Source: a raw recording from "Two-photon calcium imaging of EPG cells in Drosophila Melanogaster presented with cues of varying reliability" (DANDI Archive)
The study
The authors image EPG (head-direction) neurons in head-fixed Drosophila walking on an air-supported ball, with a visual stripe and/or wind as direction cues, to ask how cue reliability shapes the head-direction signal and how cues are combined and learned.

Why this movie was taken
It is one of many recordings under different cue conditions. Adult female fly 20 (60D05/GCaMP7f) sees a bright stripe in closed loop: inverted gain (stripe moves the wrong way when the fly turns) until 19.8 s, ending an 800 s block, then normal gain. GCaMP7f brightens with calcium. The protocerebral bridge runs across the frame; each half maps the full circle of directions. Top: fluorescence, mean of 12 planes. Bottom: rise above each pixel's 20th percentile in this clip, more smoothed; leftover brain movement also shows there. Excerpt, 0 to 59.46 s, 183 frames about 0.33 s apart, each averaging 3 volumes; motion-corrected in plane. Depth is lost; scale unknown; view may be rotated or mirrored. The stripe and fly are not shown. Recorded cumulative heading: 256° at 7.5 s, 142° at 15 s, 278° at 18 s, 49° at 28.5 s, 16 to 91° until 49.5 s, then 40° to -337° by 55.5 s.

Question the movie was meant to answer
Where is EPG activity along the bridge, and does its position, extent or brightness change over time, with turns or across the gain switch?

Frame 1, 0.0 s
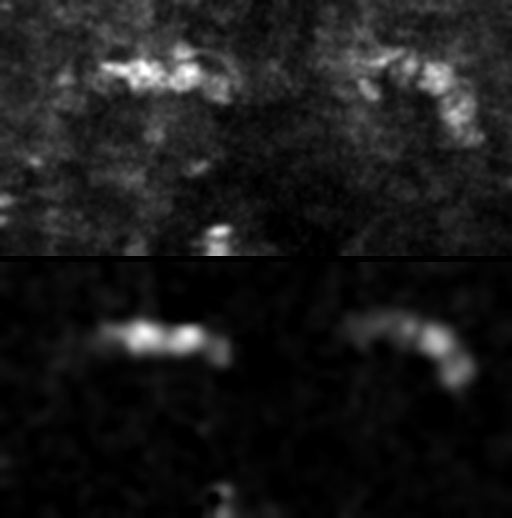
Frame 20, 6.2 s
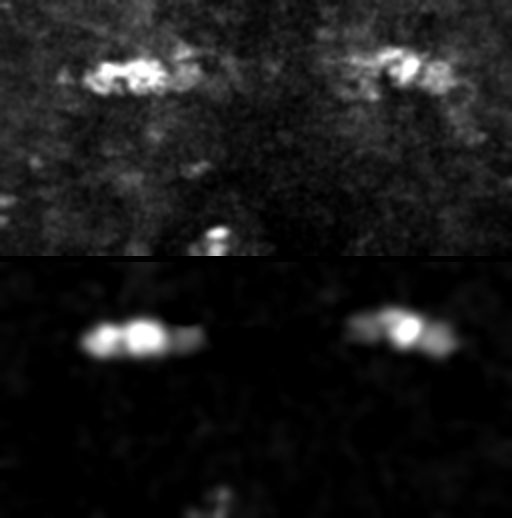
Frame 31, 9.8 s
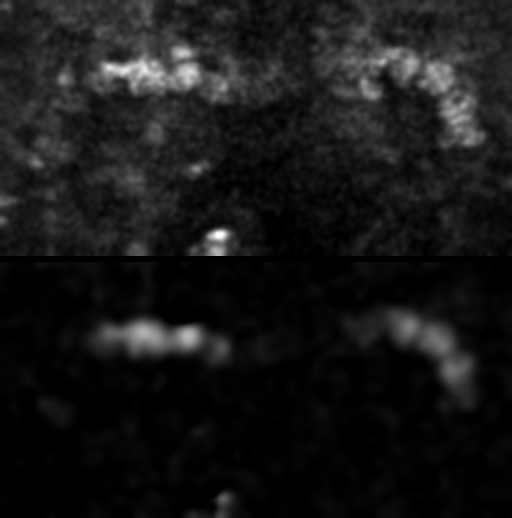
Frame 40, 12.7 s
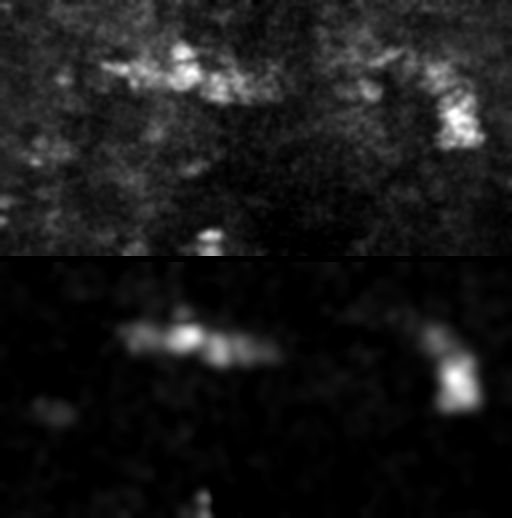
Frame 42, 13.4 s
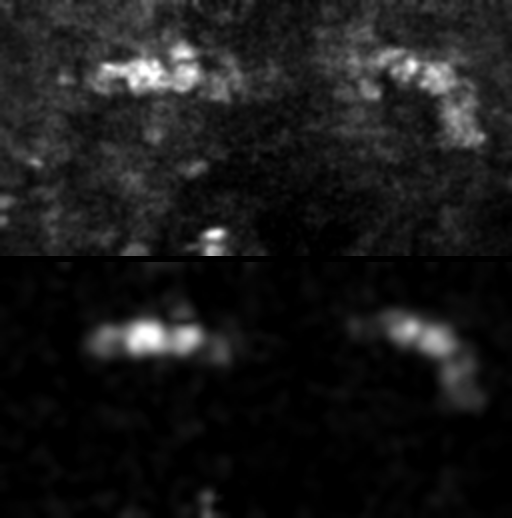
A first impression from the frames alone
Bump stays within about a third of the map while the fly covers most of a circle. Seen: from 0 to 19.8 s the bump never crosses the seam, and its centre stays within about two to two and a half glomeruli (compare 6.5, 12.7, 15.7 and 18.6 s). Recorded heading rises from 0° to 256° in the first 7.5 s, falls to 142°, then rises to 278°. The first rise alone should carry a faithful compass across most of the bridge, yet the bump ends only about one to two glomeruli from its start. The overall deficit is thus larger than the stepwise gain of about 0.45 suggests, because excursions are undone. Inference: after 800 s of inverted gain, self-motion drive and the inverted stripe may nearly cancel, leaving a restoring pull to a restricted arc. A learned mapping with very low gain is an alternative.

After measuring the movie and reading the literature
Fly's compass under-turns while its stripe moves backwards
In one fly, during the last 20 s of a long spell in which its guiding stripe moved the wrong way, the brain's compass signal stayed within about a third of its dial while the fly turned through three quarters of a circle, mostly because of one large slip in the first 8 s.

EPG neurons hold the fly's heading as a bump of activity that should rotate with every turn. Here the stripe had moved the wrong way for 800 s, and the clip catches the last 20 s before it was corrected. The tests that would settle the cause, the full block, other inverted-gain flies and the stripe's position, cannot be run here: 0 of 5 other movies have inverted gain.

The observation holds in this single stretch. Decoded from 16 glomeruli, the bump stayed within 127-141° (5-95%: about 97°) while heading covered 278°. Both bridge halves and three normalisations agree, and heading and bump align best at zero lag. Gain falls from 0.50 at 1.5 s windows to 0.07 at 9 s. Such a low 9 s gain occurs in 0 of 11 windows after the switch and 0 of 58 control windows with at least 100° of turning.

But most of the mismatch is one event. The offset slips by about 183° in the first 7.5 s, then stays near 181-185° through the switch and for 30 s after. From 7.4 s the bump range (131°) nearly equals the heading range (136°), and gain no longer falls steadily with window length. The bump's exit from its earlier arc after the switch is what this steady offset predicts, so it does not show release from a pull.

A pull toward a fixed place does improve the fit in all 13 steps (residual 19.6 to 12.0°). It survives deletions, smoothing and lags, and is absent from 14 of 14 post-switch windows. Against it, a no-pull model with left/right asymmetry reaches it in 4.5% of runs, and 13 of 108 control windows under normal gain reach it too, 12 of them when the fly turned little. It is suggestive, not shown.

The mechanism is untested. Cue conflict with unfinished remapping is my best guess (about 45%). Yet attraction to an unlearned, learned or double stripe map fits worse than plain gain. A single slip followed by ordinary tracking, and direction-dependent gain, remain live.

The nearest paper opened is the source, PMC12321575. It reports this experiment and describes flies from cue-following to heading-tracking, with unpredictable dynamics early in the block. This stretch looks intermediate (index analogue +0.26). I found no resting arc or window-dependent gain in the passages read; figures were unavailable. A model of reversed gain (PMC9286743) does not describe it in the passages read.

Averaging of volumes and planes is unlikely to create the slip; excerpting one 20 s stretch could make it look like a lasting restriction. I judge this a real, brief under-rotation in one fly, of a known kind.

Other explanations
1. One slip, then a compass with a steady offset. For: offset 181 ± 30° before and 185 ± 27° after the switch; bump and heading ranges nearly equal after 7.4 s; explains the exit from the arc. Against: slope still 0.53, and the pull fit in those 8 steps is -0.69. About 30%; compatible with cue conflict as the slip's cause.

2. Direction-dependent gain or drift. For: rises 0.39, falls 0.81 in the inverted block; the same imbalance after it (0.53, 0.91). With no pull it predicts a 113° sampled range (observed 100°) and 9 s gain 0.20 (observed 0.07); noise gives values as low in 10% and 31% of runs. Against: AICc 81.1 v 73.2; the post-switch regression shows no asymmetry (0.76, 0.77). About 15%.

3. Low learned gain. With constant gain 0.5-0.54, range and 9 s gain are both as low in 1-2% of runs. Prompt rise in gain at the switch argues against a stored gain. About 5%.

4. Artefact: misalignment, uneven glomeruli, brain motion, averaging. Zero-lag peak, agreeing halves and three normalisations argue against. Coarse heading sampling remains. About 5%.

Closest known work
Nearest, PMC12321575 (opened): same experiment, probably the same flies. Same: self-motion against inverted stripe, partial and variable remapping. Left as new: only the within-stretch description (one slip, under-rotation, a possible pull), in one fly.

PMC9286743 (opened, passages): ring-attractor model taught gain -1; succeeds, but rotation weights reverse only after about 20 hours. Same: opposing visual and self-motion drive. Differs: simulation, learning in self-motion connections; no fixed arc in the passages read.

Not opened, abstract openings only: PMC5440168 (turn-driven shift of the fly compass), PMC10060160 (mouse head-direction drift and reorientation), PMC11065082 (attractor gain recalibration model), PMC12724720 (octopamine and compass plasticity). None of these openings mentions an inverted stripe.

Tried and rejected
- Misalignment: lag scan peaks at zero in both blocks.
- Decoder bias: three normalisations and both halves agree.
- Noise-made pull: nulls, lagged regressor, leave-one-out; the asymmetry null is not excluded (4.5%).
- Stripe-map attraction, unlearned, learned or both: worse than plain gain.
- Pull as specific to inverted gain: not upheld in low-turning windows (12 of 50 control windows); upheld only where turning is at least 150° (0 of 42 control, 0 of 7 post-switch; overlapping). Whole-clip control fits near 0 had hidden this.
- Exit from the arc as 'release' by the switch: withdrawn; a steady offset predicts it.
- Open-loop movie: no closed-loop relation to heading, not informative.

